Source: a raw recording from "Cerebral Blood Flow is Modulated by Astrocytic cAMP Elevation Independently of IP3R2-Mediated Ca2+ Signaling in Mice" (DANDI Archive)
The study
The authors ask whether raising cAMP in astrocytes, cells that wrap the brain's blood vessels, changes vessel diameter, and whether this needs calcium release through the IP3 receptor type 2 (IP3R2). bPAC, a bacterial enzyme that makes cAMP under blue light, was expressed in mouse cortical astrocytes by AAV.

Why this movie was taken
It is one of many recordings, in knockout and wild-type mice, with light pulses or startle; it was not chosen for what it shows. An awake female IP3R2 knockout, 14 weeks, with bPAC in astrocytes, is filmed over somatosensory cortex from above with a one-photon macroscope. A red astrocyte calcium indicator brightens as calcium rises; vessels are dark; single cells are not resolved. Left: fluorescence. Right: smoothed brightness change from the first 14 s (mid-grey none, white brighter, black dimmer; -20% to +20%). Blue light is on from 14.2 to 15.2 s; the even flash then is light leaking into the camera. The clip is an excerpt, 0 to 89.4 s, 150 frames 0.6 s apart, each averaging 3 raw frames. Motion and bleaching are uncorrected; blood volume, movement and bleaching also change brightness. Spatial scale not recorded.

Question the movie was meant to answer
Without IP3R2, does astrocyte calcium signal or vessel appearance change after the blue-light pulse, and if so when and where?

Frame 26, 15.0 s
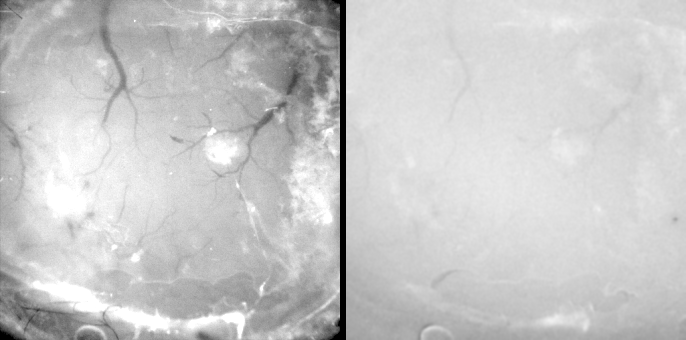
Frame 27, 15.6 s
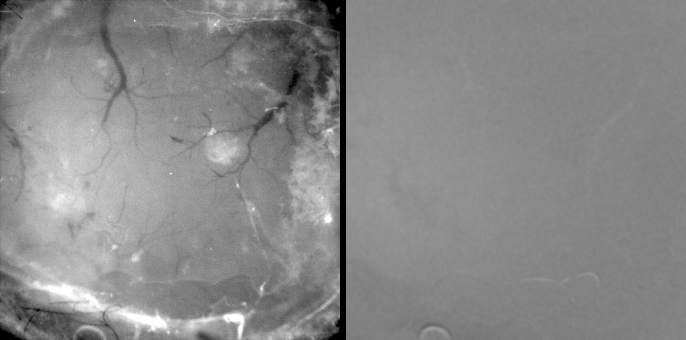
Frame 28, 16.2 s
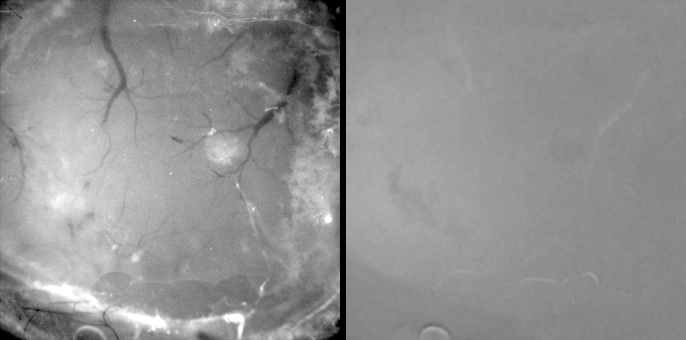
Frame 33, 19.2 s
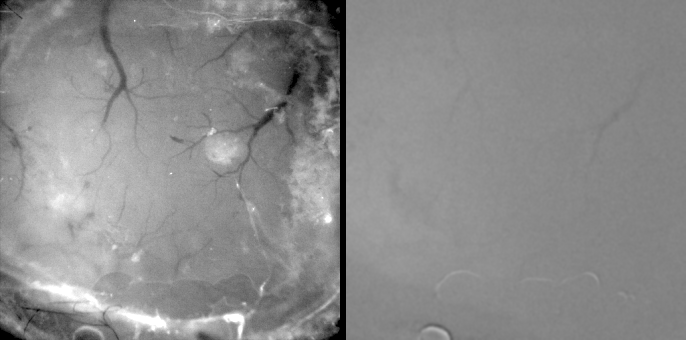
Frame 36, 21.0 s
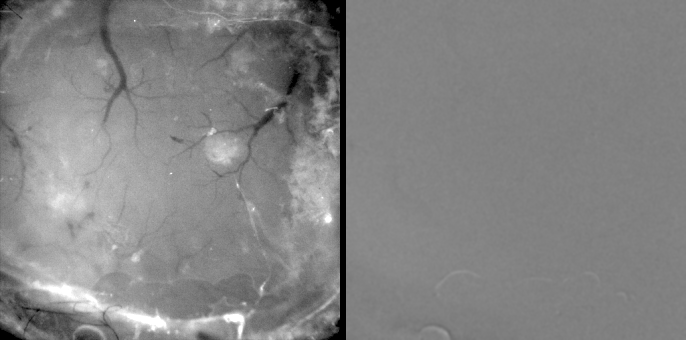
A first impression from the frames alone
A brief, broad rise in the astrocyte indicator signal follows the light although IP3R2 is absent. Frames: the signal is above baseline in the first frame free of blue light (15.6 s). It holds at about 3.5 to 4% from 16.8 to 18 s and is nearly neutral by 21.0 s, with no source and no moving front. It grows after the light ends, so leftover leak or a fast-decaying blue-light effect on the indicator fits poorly. Known: IP3R2 is the main store-release route for astrocyte calcium. Inference: cAMP could raise calcium through membrane entry or other stores, but less absorbing blood or arousal caused by the flash could also brighten the tissue. The notes report similar pulse-linked rises in other recordings of the dataset, including one wild-type, which ties the rise to the pulse but not to cAMP.

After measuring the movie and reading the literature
Brain-surface glow after blue light despite missing IP3R2
In mice lacking the main calcium-release channel of astrocytes, a one-second blue flash is followed by a real, few-second brightening of a red calcium indicator across the cortex; it also occurs in the one normal mouse filmed, and without animals lacking the light-driven enzyme it cannot be assigned to cAMP or even firmly to calcium.

No pulse movie without bPAC, and none with a calcium-insensitive red protein, was available, so the cause of this signal is untested. What is seen is a brightening of the red indicator after a 1 s blue pulse in a mouse without IP3R2, the main store-release channel of astrocytes.

The brightening is real. It is 1.7% at 15.6 s, 3.6 to 4.1% from 16.2 to 18.0 s and 0.4% at 21.0 s. The matched measure is 3.85%, where 100 spontaneous windows never exceed 0.94%. The image does not shift, and averaging or excerpting could not produce a rise that grows after light-off. It exceeds every spontaneous window in 5 of 5 pulse movies, from two knockout mice and one wild-type. The same mouse's startle movie stays at or below 1.0%, though startle times are not stored. The left-sided strength occurs in 5 of 5 movies with different vessel layouts, so it is unlikely to concern the nearby vessel.

Is it blood? Spontaneous changes move vessels more than adjoining tissue. The evoked rise has a lower slope than the spontaneous median in 5 of 5 movies, but falls outside the whole spontaneous range in only 3 of 5. At 18.0 s vessel contrast is unchanged with tissue up 3.9%. Blood is probably a minor part; capillary blood was not measured.

Is it the indicator reacting to blue light? Growth after light-off exceeds all spontaneous steps in 4 of 5 movies, and decays at the published half-lives misfit 5 of 5. The long flat plateau, however, is found only in the main movie, and a signed mixture of near-cancelling components fits it within noise. That fit needs implausibly large opposed terms, but the indicator is unnamed, so photophysics stays open at about 0.35.

My judgement (inference): a calcium rise not needing IP3R2 is the leading explanation, about 0.45, with cAMP as its cause only about 0.2. Two of four knockout movies exceed the wild-type and two fall short, so the early rise shows no IP3R2 dependence, as an artefact also would. A wild-type tail absent in knockouts is a lead from one recording.

The source paper was not found in the open collection; the record does not describe the rise. The nearest paper opened shows, in cultured astrocytes, a light-driven Gs receptor raising calcium through adenylate cyclase and ATP. New would be the same in awake cortex without IP3R2, which these data do not prove. Decisive tests: the same pulse in knockouts with indicator but no bPAC, and with bPAC plus a calcium-insensitive red protein.

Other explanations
1. Blue-light photoactivation or mixed photophysics of the red indicator (about 0.35). FOR: a known artefact needing only light; indicator not named; present in both genotypes; a signed mix of a 0.94 s component and a freely fitted one (half-life 1.1 s) fits 104 to within baseline noise (rms 0.33 against SD 0.41), and 084 and 101 also. AGAINST: published decays (0.56 and 0.94 s half-lives), added as positive terms, miss badly in 5 of 5 (rms 1.6-5.2%), and even with free signs in 5 of 5 (0.7-2.3%). The good fits need opposed terms of about 55-250% that nearly cancel, and the wild-type still misfits (1.17). Not excluded.
2. Less absorbing blood (about 0.12 as main cause). FOR: in 104 vessel contrast rises 0.3-0.6% at 15.6-16.2 s, predicting about 0.7% tissue brightening; evoked slope lies inside the spontaneous range in 2 of 5. AGAINST: at 18.0 s contrast is +0.01% with tissue +3.9%; in wild-type contrast falls 0.4-0.7% while tissue is up to +8%. Light alone is reported to dilate. Capillary blood is not measured by this test.
3. Movement or other arousal effects on the image (about 0.06). FOR: awake, no sham flash; 084 shifts 1.85 px. AGAINST: 0-0.05 px in the other four; startle movie maximum 1.0%, though startle times are unknown.
4. Leftover leak (below 0.02): signal grows after light-off and the maps differ.
5. Bleaching or drift: pre-trend -0.07%/10 s in 104; cannot make a rise, may add to the later undershoot (24-40 s mean -0.4 to -3.9% in 4 of 4 KO movies, +1.8% in the one wild-type).

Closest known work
Nearest: PMC4169180 (passages read): in cultured astrocytes a light-driven Gs receptor (optoβ2AR) raises calcium through adenylate cyclase, largely via released ATP and P2Y1. Same: light-driven cAMP signalling, then astrocyte calcium. Differs, and what would be left as new: awake cortex, bPAC instead of a receptor, no IP3R2. That remainder is unproven here.
PMC3586699 (passages read) and PMC4846379 (passages read): blue light brightens R-GECO1 and jRGECO1a without calcium. Same: red signal after blue light. Differs: under 1 s half-life in purified R-GECO1.
PMC11095934 (passages read): the same artefact for RdLight1 in vivo, hundreds of ms.
PMC5290324 (passages read): blue light dilates vessels in naive mice with no astrocyte calcium increase. Differs: fibre-delivered trains; opposite brightness expected.
PMC10487464 (passages read): blue-light Optoα1AR raises astrocyte calcium about 30 s with little vessel change; Gq, not cAMP.
PMC6981284 (passages read): startle raises astrocyte calcium without a cAMP surge; no IP3R2 knockout in the passages read.
Srinivasan et al. 2015 (cited title seen; searched in a check, not found, not opened): calcium in Ip3r2-/- astrocytes during startle; a lead only.

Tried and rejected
Display scaling: panels agree. Movement: shift 0 in main. Spontaneous fluctuation: 3.85% against a maximum of 0.94%. Moving front: strips rise together. Simple photoactivation decay: rejected in 5 of 5; signed mixtures not rejected. Whole-map correlation was uninformative: evoked and spontaneous maps correlate 0.80-0.92, which would also suit a shared blood cause, but both follow labelling and window shape. Vessel diameter was not measured, only contrast: in main it dips 0.67 points at 19.2 s, but spontaneous dips reach 0.64, so dilation is not established; the early contrast rise is likewise small. The response falls from 101 to 104 and from 084 to 086 together with baseline brightness; recording order and light dose are not known for all, so bleaching and a fading response cannot be separated.

